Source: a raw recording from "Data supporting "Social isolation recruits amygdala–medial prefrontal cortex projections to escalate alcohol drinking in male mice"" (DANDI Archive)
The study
The authors image neurons of the basolateral amygdala or medial prefrontal cortex in male mice, before or during social isolation, in a cued two-bottle drinking task and a resident-intruder task. They ask how isolation and the amygdala-prefrontal pathway affect alcohol drinking and neural responses to alcohol and social contact.

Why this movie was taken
It is one trial (27 of 30) from one of many sessions, not chosen for what it shows. Mouse Cohort13b-M3-1, during social isolation, moves freely with a head-mounted one-photon miscroscope (miniscope) over a GRIN lens in prelimbic cortex. GCaMP7f brightens when a neuron is active; genotype is not given. Left: background-filtered fluorescence. Right: each pixel minus its 25th percentile in the clip, a difference in raw units, not dF/F. The clip covers 0 to 59.7 s in 200 frames, about 0.3 s apart, each averaging 3 raw frames. A cue light at 9.8 s signals about a minute of access to 15% alcohol and water. Amygdala axon terminals are optogenetically stimulated on this trial; on and off times are not stored. Alcohol licks: 6, from 46.2 to 47.0 s; no water licks recorded. No motion or bleaching correction was added; scale and orientation are unknown.

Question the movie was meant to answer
Does activity of prelimbic neurons change around the cue, the stimulation trial or licking, and if so where and when?

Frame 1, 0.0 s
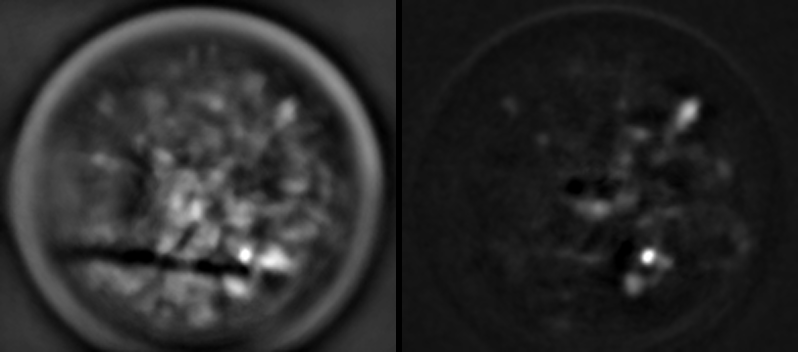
The prelimbic cortex is already active in a sparse, scattered way about 10 s before the cue. One compact neuron beside the dark band, probably a blood vessel absorbing light, stands far above its own low level. An elongated source farther away, perhaps a soma with a proximal process or two overlapping cells, is also raised, with weaker sources between them and beside the vessel. Most of the field sits near its low level, although the filtered view shows many resting or out-of-focus GCaMP-filled profiles there.

Spikes open voltage-gated calcium channels, and calcium binding brightens GCaMP7f. The signal outlasts the spikes, so one frame cannot say whether these cells are firing now or still clearing calcium. Dark patches next to bright sources, and a faint streak along the vessel, could reflect slight brain movement or filtering, so they are not evidence of inhibition.

In other work, amygdala axons release glutamate onto prefrontal pyramidal cells and interneurons, so driving them can excite some neurons and suppress others through local inhibition. This trial asks whether that input, the cue or alcohol licking by an isolated mouse changes which cells are active. The present pattern is the pre-cue reference, assuming stimulation, whose timing is unknown, has not begun.

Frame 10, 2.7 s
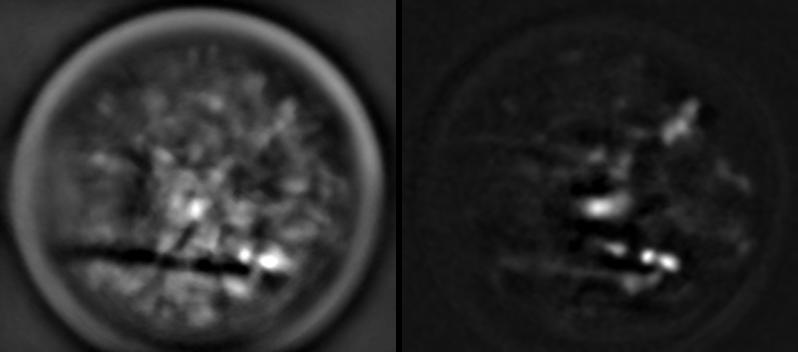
Several prelimbic neurons become more active about 7 s before the cue, while others decline, so the active set is already turning over. Between about 1.8 and 2.7 s, a central cell and the neighbour just beyond the compact neuron brighten steeply, and a weaker source along the vessel emerges. The compact neuron dims only slightly and stays near the display's ceiling. Rises over roughly a second fit short bursts of spikes loading calcium faster than it is cleared; the slower fall fits reduced firing with lingering calcium.

The elongated source loses signal at its far end while its near end gains by about half, peaking near 2.1 to 2.4 s. Opposite changes at the two ends strongly favour two separate, overlapping cells over one soma with a process. The vessel streak changes too, so the source at its edge is the least certain; the larger rises stay in place and are harder to blank out as movement, which is well under one cell width. Dark halos growing around them are probably filtering, not inhibition.

Neither cue nor licking can be the trigger. Ongoing network activity or the animal's behaviour probably is, but stimulation cannot be excluded.

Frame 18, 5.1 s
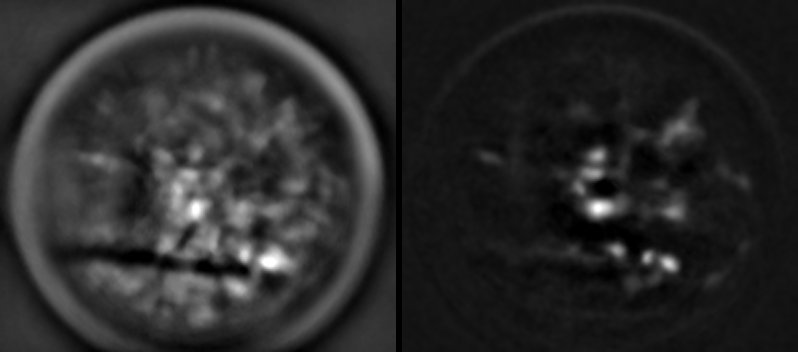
Activity passes to additional prelimbic neurons still about 5 s before the cue, while cells recruited earlier fade. A cell between the central neuron and the edge of the field comes on from 3.0 s, peaks at 3.9 s and then slips back. Another, on the side of the central neuron away from the vessel, climbs until about 4.5 s, and by 4.8 s two sources have lit up between them. The central neuron stays strongly raised, but its shoulder on one side dims, so that shoulder is probably a separate, overlapping cell. The compact neuron, its neighbour and the vessel-edge source decline, as expected if calcium is being cleared faster than new spikes bring it in.

These staggered onsets look more like ongoing network activity than one shared trigger, though stimulation could still recruit cells at different delays. The dark gap among the newly active cells is probably filter surround, not inhibition. A distant source beside a thin streak jumps up by 4.2 s and fades smoothly; the fast rise and slower fall fit a neuron's burst better than slight movement.

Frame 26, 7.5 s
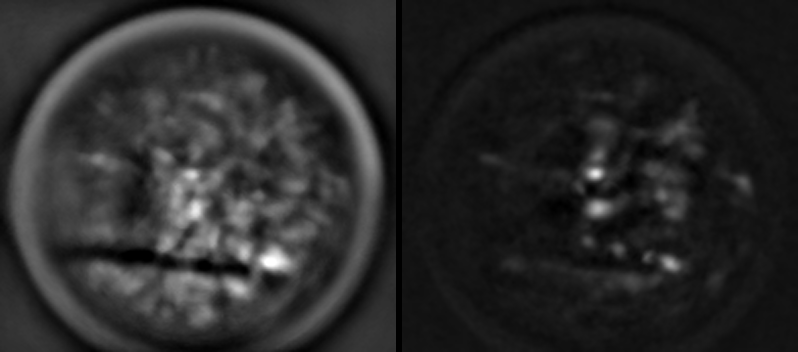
Prelimbic activity wanes overall in the last seconds before the cue, while a few cells still take over from others. The area of strongly raised signal halves, from about 3.6% of the field at 3.6 s to 1.9% by 7.2 s. Of the two sources that lit up at about 4.8 s, the one nearer the central neuron's far-side neighbour climbs to a peak at 6.6 s and eases only slightly, probably after continued spiking, while its partner fades. The central neuron and the vessel-side cells decline steadily, taking several seconds to lose half their signal. GCaMP7f falls by half in well under a second in other preparations (PMC10060165, PMC12045362), so these cells probably taper their firing rather than stop, unless calcium clears unusually slowly here. Toward the field edge, a cell beside the one recruited at about 3 s rises to 6.6 s, then eases as weaker, diffuse signal spreads around it, perhaps from out-of-focus cells or neuropil.

The dark gap lightens as the central neuron dims, supporting filter surround over inhibition. A faint source between the central neuron and the vessel appears by 7.2 s, but the vessel streak shifts too, so movement may contribute.

Neighbours rising and falling independently still suggests ongoing network activity, with no field-wide response suggesting stimulation.

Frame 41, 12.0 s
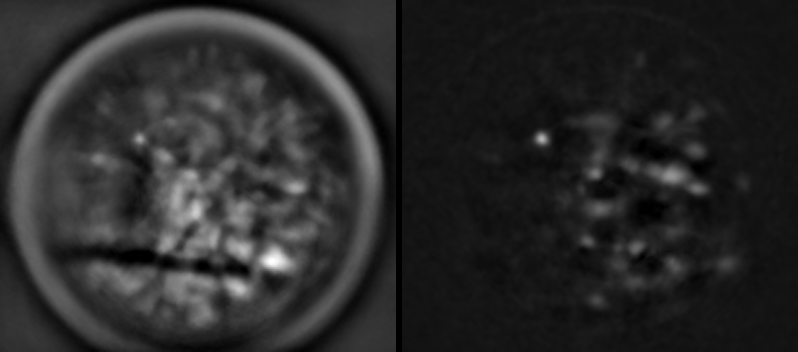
The prelimbic neurons keep changing partners across the cue at 9.8 s, with no field-wide jump; the strongly raised area is near its lowest, about 1.3% of the field at 9.9 s. Two cells come on first, one across the vessel by about 8.4 s and one toward the field edge at nearly the same time. An isolated, compact neuron on the far side of the field from the vessel follows by 9.0 s, climbs until about 10.5 s and then holds before easing, so its activation began before the cue. Another cell toward the field edge also rises by 9.6 s. None of these onsets can be a cue response.

A neighbouring row of cells is the better candidate. It first came on between about 6.5 and 9 s, so it was already weakly active, but it strengthens again from about 10.2 to 12.0 s, with its outermost member brightening last, as do two small sources near the vessel. The cue, the mouse's reaction to it or stimulation could drive this, but similar turnover occurred beforehand.

The central neuron, its bright neighbour and the compact vessel-side neuron keep declining. The dark gap deepening beside the strengthening row is probably filter surround, although reduced activity there is possible.

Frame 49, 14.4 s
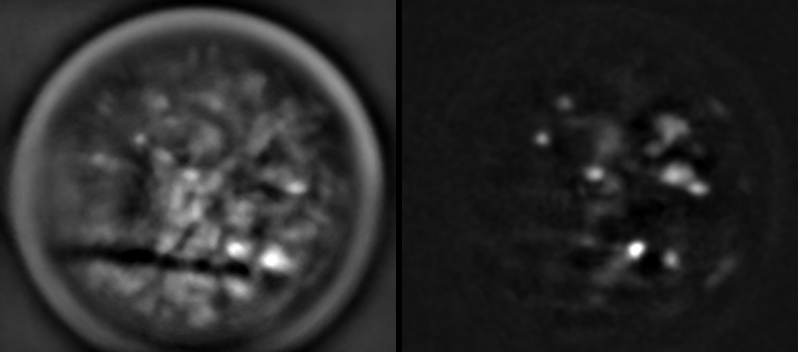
Prelimbic activity recovers 2 to 5 s after the cue: the strongly raised area grows from about 1.5% of the field at 11.7 s to 2.8% by 13.5 s, with more strong sources, not fewer. Of the two small vessel-side sources noted at 12 s, one climbs until it reaches the display's ceiling just after 14 s, so its neuron is probably still spiking and loading calcium faster than it clears. Its neighbour peaks near 13.5 s and then declines, as after a shorter burst. A streak along the vessel shows slight movement, but it fades while the first cell keeps rising, so movement cannot explain that gain. The cell's faint diagonal tail is less certain.

The strengthened row's two outer members peak together at 13.5 s and then ease, while its inner end fades, consistent with separate cells. Toward the field edge, an irregular patch, probably several overlapping neurons, grows until about 13.5 s. From 13.8 s the central neuron's bright neighbour, which dominated at 6.6 s and then faded, brightens again at the same site, so a known cell is firing a second time. The isolated compact neuron keeps fading.

Recruitment after the cue fits a delayed cue, behavioural or stimulation effect, but its staggering still resembles earlier turnover, and the rise before 4 s was as large with no event. Licking has not begun.

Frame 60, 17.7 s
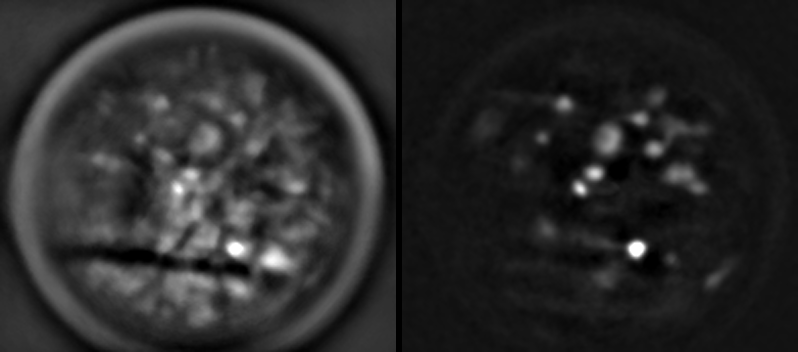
Prelimbic activity shifts from the row and irregular patch to a central group of neurons 5 to 8 s after the cue, and the strongly raised area peaks at about 3.7% of the field near 15.5 s. Beside the re-firing central neighbour, its partner from about 5 s returns too: it appears by 15.0 s, climbs steeply until about 16.5 s and then holds near the display's ceiling, as if a burst gave way to spiking that roughly balances calcium loss. The neighbour led the partner in both episodes, so these two touching cells probably share input, or one helps to drive the other. A broader, rounder source nearby builds more slowly throughout; it is probably a slightly out-of-focus soma, or several cells blurred together.

The row fades, and the patch fades too but leaves a compact member at its near edge, supporting overlapping neurons. The vessel-side neuron stays at the display's ceiling, so a plateau in its firing cannot be told from a further rise, while its neighbour decays and its diagonal tail weakens, so the tail is probably not its process.

Two further sources strengthen only by 17.1 to 17.7 s, one rebounding after dimming. Such staggered onsets still show no sharply time-locked response to cue or stimulation. The dark spot beside the central pair may be filter surround, though reduced activity is possible.

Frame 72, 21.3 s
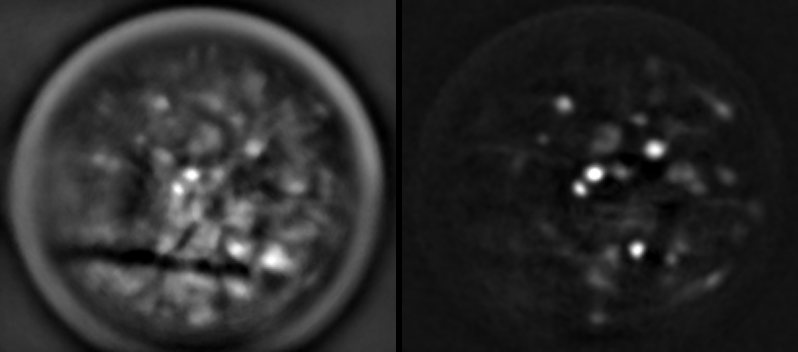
Activity narrows further within the central prelimbic group 8 to 11.5 s after the cue, while the vessel-side neuron finally declines. That neuron loses signal gradually from about 18.9 s but stays strongly raised, as expected if firing has slowed and calcium is still being cleared. Of the central pair, the cell nearer the broad source climbs until about 20 s and then holds, while its partner dims, so these touching cells are separately driven.

A neuron farther from the vessel rises by 18.9 s, sags slightly, then strengthens again by 21.3 s, probably from renewed spiking. A weak source emerges by 18.9 s where the dark spot beside the pair had been, so a cell probably lies there. The broad source fades unevenly into a crescent, making several blurred cells somewhat more likely than one soma.

Two sources toward the field edge join only after about 20 s. This staggered turnover still shows no shared cue or stimulation response, and precedes licking.

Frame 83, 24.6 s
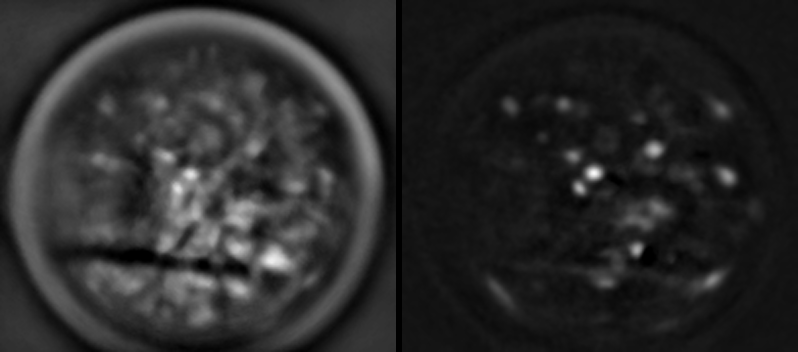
Prelimbic activity spreads out again 12 to 15 s after the cue, as the strongest neurons fade and weaker ones join. The vessel-side neuron and the neuron that had strengthened by 21.3 s dim steadily, as expected when calcium clearance outpaces new firing; the central pair fades more slowly.

Between that pair and the vessel-side neuron, an arc of signal emerges by 21.9 s and peaks around 22.5 to 22.8 s with a thin tail. The tail then fades while a broader patch grows beside the arc. This is probably several overlapping cells active in turn. The tail could be a calcium-filled process, but slight movement is possible.

A field-edge cell brightens from about 22.5 s, a cell beside the central pair appears by 23.4 s, and an isolated one far from the vessel by 24.0 s. A streak near the lens rim also grows, perhaps a cell stretched by edge aberration. These staggered onsets again show no shared stimulation response, although a delayed or cell-specific one remains possible.

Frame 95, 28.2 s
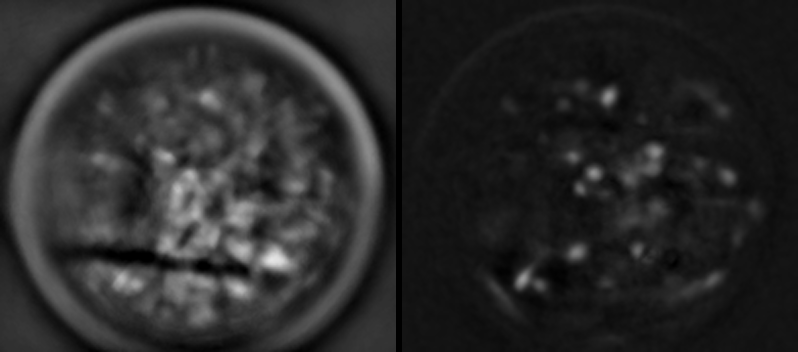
Prelimbic activity moves to the far field and then across the vessel 15 to 18 s after the cue, while the central pair keeps fading. A compact neuron far from the vessel appears by 25.2 s, climbs steeply to a peak around 26.4 s and then declines, fitting a brief burst followed by calcium clearance. Its rise is plain in the filtered view too.

Across the vessel, one cell comes on by 25.2 s; an elongated neighbour follows from about 27 s and overtakes it by 28.2 s. A source at the vessel's near edge emerges only by 27.6 s. Changes in the vessel's darkness suggest slight movement, making that edge source less certain.

Beside the neuron that had strengthened by 21.3 s, a partner grows by 27.0 s, then a patch toward the central pair by 28.2 s, probably separate overlapping cells recruited in turn. The dark gap lightens there, again favouring filter surround over inhibition.

These staggered onsets still reveal no shared stimulation response, and licking remains 18 s away.

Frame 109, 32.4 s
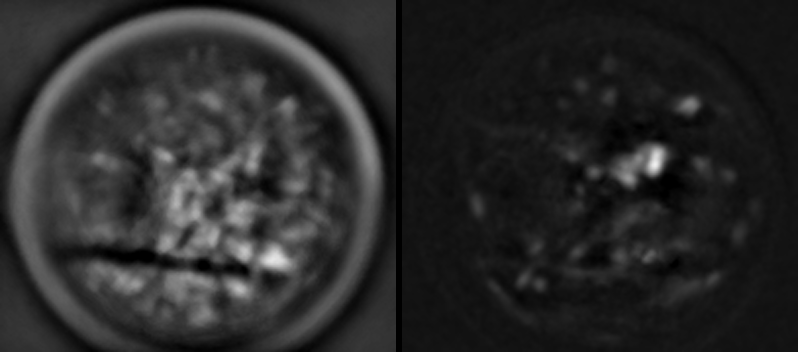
Prelimbic activity concentrates in one tight cluster 19 to 23 s after the cue: the neuron that had strengthened by 21.3 s, its partner and the patch toward the central pair. The patch sharpens into a compact source, peaks near 30.3 s and then eases. The others form a ring-like group by 29.7 s; its vessel-facing side then climbs to dominate by 31.8 s and stays strong. A single soma with a GCaMP-free nucleus could look ring-shaped, but one side brightening alone and the size of the ring favour several overlapping neurons firing in turn, perhaps through shared input or local excitation.

A separate cell toward the field edge appears by 30.9 s and strengthens, visibly in the filtered view too. The central pair, the far-field neuron and the elongated cell across the vessel decay, as expected for calcium clearance. Dark flanks deepen as the cluster brightens, again probably filter surround; changing darkness along the vessel indicates slight movement.

This local surge could include a delayed stimulation effect, but its sequential onsets do not show one, and licking is still 14 s away.

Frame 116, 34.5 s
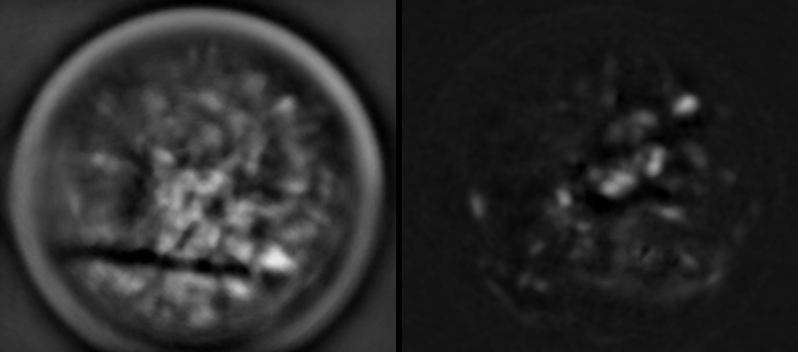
Several prelimbic neurons join almost together about 23 to 24 s after the cue, while the ring-like group that dominated the cluster loses strength. Its brightest side falls after about 32 s, as expected if firing slows and calcium is cleared. The neighbouring patch extends and brightens on its vessel-facing side by 33.6 s, and by 34.5 s it rivals or exceeds the ring, so activity probably passes to another overlapping cell.

Between 33.0 and 33.6 s, an elongated source appears across the cluster's dark flank, along with a diffuse patch near the old central pair. The elongated source lies where a cell came on at about 3 s, so a known neuron is probably firing again. A small shift of the vessel at 33.6 s suggests movement, but it is too small to account for the source, which outlasts it and then decays, and the patch's compact part sharpens into a probable soma as its haze fades. Two more sources then grow between the cluster and the strengthening field-edge cell.

This clustering in time could reflect shared input, including stimulation, but it is no tighter than the recruitment 2 to 4 s after the cue and is within what independently timed cells would produce. Licking is still about 12 s away.

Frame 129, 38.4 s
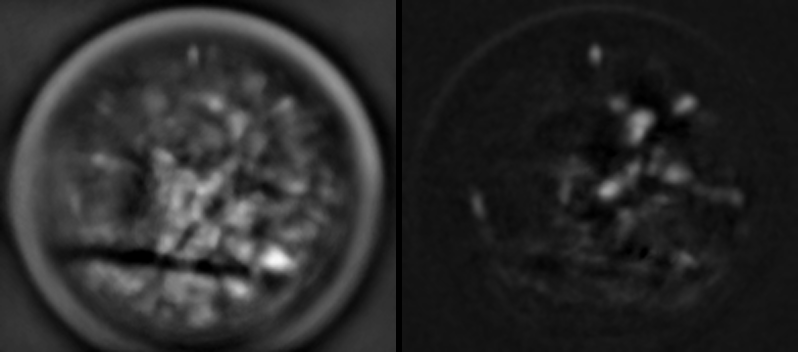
Prelimbic activity moves from the dense cluster toward neurons farther from the vessel, 25 to 29 s after the cue. The ring-like group keeps fading, while the adjoining patch narrows to one compact, persistently bright neuron by 36.6 s, so overlapping cells there probably differ in how long they spike. Beside the ring, the row's two outer members from just after the cue come back together from about 34.8 s: the larger grows to 37.2 s before easing, the outermost peaks weakly by 35.7 s. Their joint return suggests shared input or mutual excitation, without a second cue to explain it.

The two diffuse sources between the cluster and the field-edge cell resolve into one strong, elongated source that climbs throughout, probably one or two overlapping somata still loading calcium. A small neighbour joins by 36.6 s and an isolated cell near the far lens rim by 37.2 s, the latter clear in the filtered view too. The field-edge cell, the elongated source on the dark flank and the soma near the old central pair decline, fitting calcium clearance.

A streak toward the lens edge at 38.4 s coincides with a change along the vessel, so movement may contribute, although its compact end was already rising by 36.9 s. The staggered onsets elsewhere weaken the idea of one shared drive, and licking is still about 8 s away.

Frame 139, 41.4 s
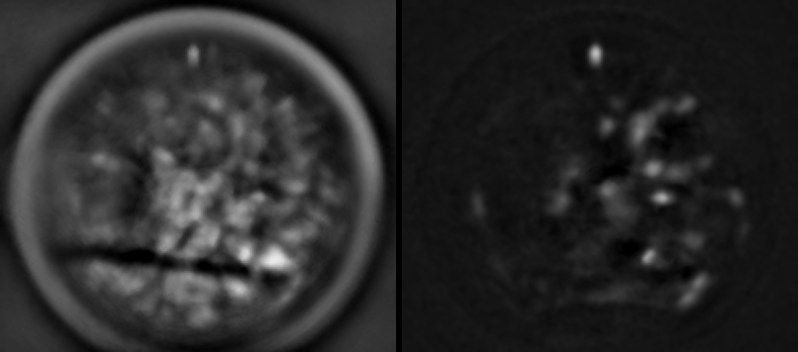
Prelimbic activity shifts from the elongated source and its companions to compact neurons nearer the vessel, 29 to 32 s after the cue. One cell on the vessel-facing side of the old cluster and another at the vessel's near edge are both rising by 39.0 s, climb until about 40.5 s and then level off or ease, fitting bursts that end as calcium loss catches up. The vessel-edge cell sits where the compact neuron was brightest as the clip opened, so that neuron is firing again, as it had more weakly near 31 s. It also emerges in the filtered view and persists, making movement an unlikely sole cause. An elongated source across the vessel brightens over the same period.

The earlier elongated source and the persistently bright compact neuron of the cluster fade. The streak toward the lens edge resolves into a compact end that peaks near 39.3 s, so a cell probably lies there and movement alone does not explain it.

By 41.4 s, the far-rim cell surges a second time, two small cells strengthen, and a diffuse patch spreads beside the cluster's compact neuron, probably out-of-focus cells or neuropil. The two near-synchronous onsets could reflect shared input, including stimulation, but later recruitment is staggered, and licking is still about 5 s away.

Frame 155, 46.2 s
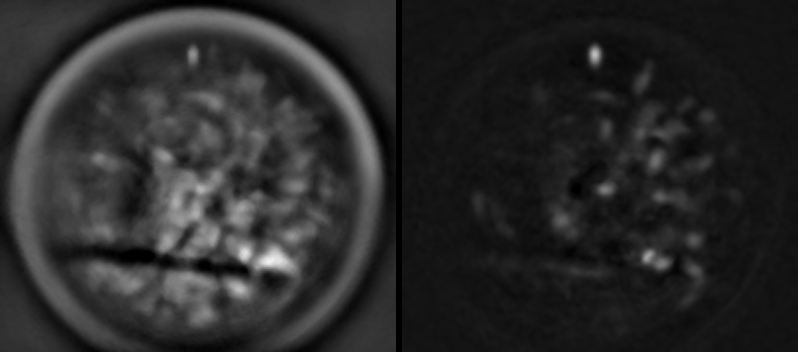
Prelimbic activity first holds up and then falls away as the mouse approaches its first alcohol lick at 46.2 s: the strongly raised area is about 2.4% of the field at 43 to 44 s and only 1.3% by 45.9 s. At the vessel's near edge, a cell touching the re-firing compact neuron comes on from about 41.7 s and strengthens until about 42.6 s. The compact neuron then surges from 43.5 to 44.4 s, clearly in the filtered view too, before both ease. Their alternation indicates two separately driven neurons, the compact one probably firing a new burst.

The elongated source farther from the vessel briefly recovers, then fades from about 43 s. A source beyond it, toward the lens rim, peaks around 44 s, and a compact neuron nearer the vessel appears by 44.7 s and persists. The diffuse patch disappears while its compact neighbour remains, so they are probably separate sources. The dark gap lightens too, again favouring filter surround.

The far-rim cell peaks near 42.9 s and has lost about a third of its rise by the first lick. Against the decline, a cell at the vessel's end begins climbing at about 45.6 s, and a central patch rebrightens at 46.2 s beside a vessel streak. The clearer onsets precede licking, so they could accompany approach or stimulation, but cannot be responses to alcohol on this trial.

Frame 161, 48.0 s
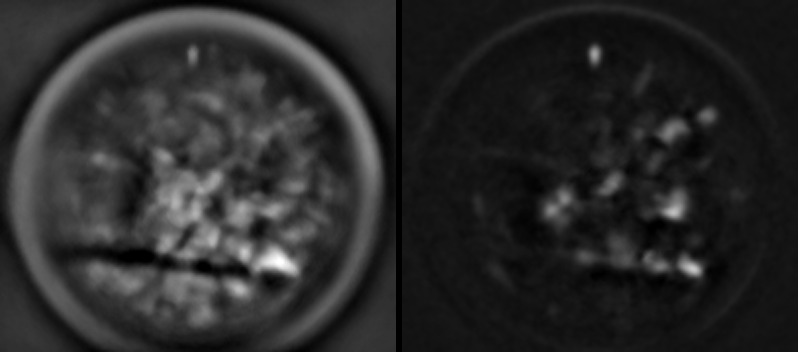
Several separate groups of prelimbic neurons rise together during and just after the six alcohol licks, and the strongly raised area doubles from 1.3% of the field at 45.9 s to 2.7% by 47.7 s. The central patch that was rebrightening at the first lick grows into three lobes by 47.1 s, probably overlapping cells, then levels off by about 47.7 s. A field-edge group gains from about 46.8 s, and its vessel-facing side keeps climbing after licking stops. The cell at the vessel's end, already rising before the first lick, and a source farther out also gain, fitting continued calcium loading. The compact central neuron becomes elongated, perhaps as a neighbour joins, while the earlier vessel-edge pair fades.

The tissue shifts slightly during licking, and the lens rim brightens, but the shift could account for only a small part of these gains, which survive its removal. Diffuse signal along the vessel is less certain.

The timing fits licking, taste or reward. However, the vessel-end cell and the patch began by or before the first lick. Part of the patch and the vessel-facing field-edge cell had also brightened together at about 33 s with no licking, so this group can be recruited without alcohol. The number of cells joining is about the same as in earlier bouts. Approach, stimulation or ongoing network activity therefore remain alternatives.

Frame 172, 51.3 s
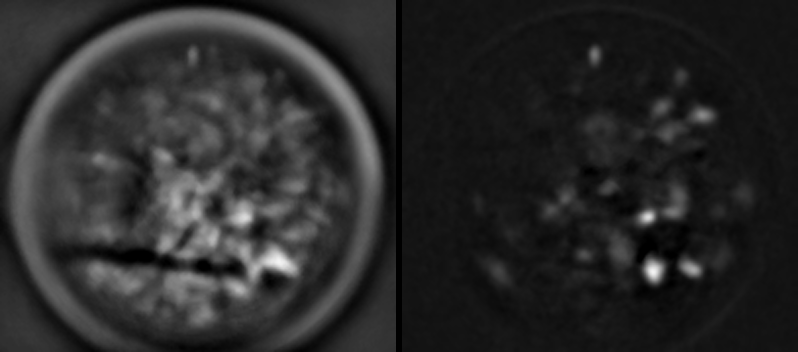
Prelimbic activity passes from the groups that rose around licking to a few compact neurons, 1 to 4 s after the last alcohol lick. The central three-lobed patch and the field-edge group fade, and the cell at the vessel's end peaks near 48.6 s and then declines alongside them, as expected if spiking slackens and calcium is cleared.

Beside the field-edge group, a neuron comes on at about 48 s, climbs until about 50 s and stays strong, clearly in the filtered view too. A source overlapping the vessel's end climbs throughout to become the brightest, so its cell is probably still spiking. The tissue shifts briefly at 50.1 s, but both rises begin earlier and outlast it. The dark region between them deepens, probably from filter surround, though reduced activity is possible.

The diffuse vessel-side signal partly resolves into a persistent patch, so out-of-focus cells or neuropil probably contribute to it. These staggered onsets could reflect taste, reward or leaving the spout, and stimulation remains possible.

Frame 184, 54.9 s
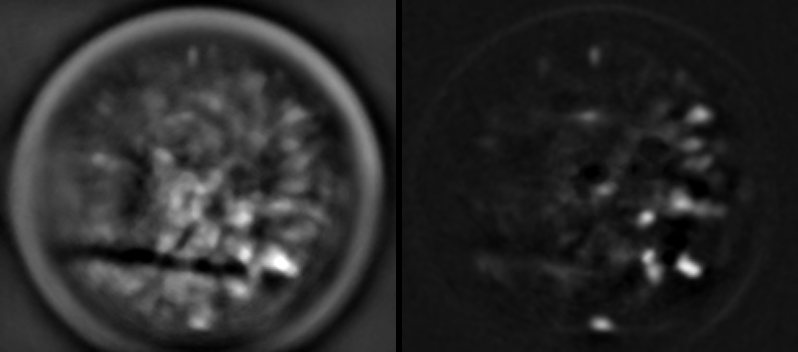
Prelimbic activity passes to other neurons 5 to 8 s after the last alcohol lick, with renewed firing in some cells and new recruitment in others. The compact neuron beside the field-edge group brightens to a peak near 52.5 s and then falls steadily, fitting a further burst followed by calcium clearance. The cell just beyond the vessel's end, which had been declining, rebounds from 52.2 s to about 53.4 s, probably through new spiking, then eases. The tissue makes its largest shift of the clip at 52.5 s, for about one frame, so movement may distort that moment, but the rebound outlasts it.

The source overlapping the vessel's end fades while a small lobe beside it emerges by 53.7 s and grows. The lobe lies where the compact vessel-edge neuron fired at the start of the clip and again before licking, so that neuron is probably bursting once more. Across the vessel, a neuron near the rim appears by 53.1 s and climbs throughout, clearly in the filtered view too. Field-edge cells farther from the vessel strengthen gradually, and a tail joins the nearer group only after 54 s.

Onsets this late and staggered fit ongoing turnover or post-drinking behaviour better than a direct lick response; stimulation remains possible.

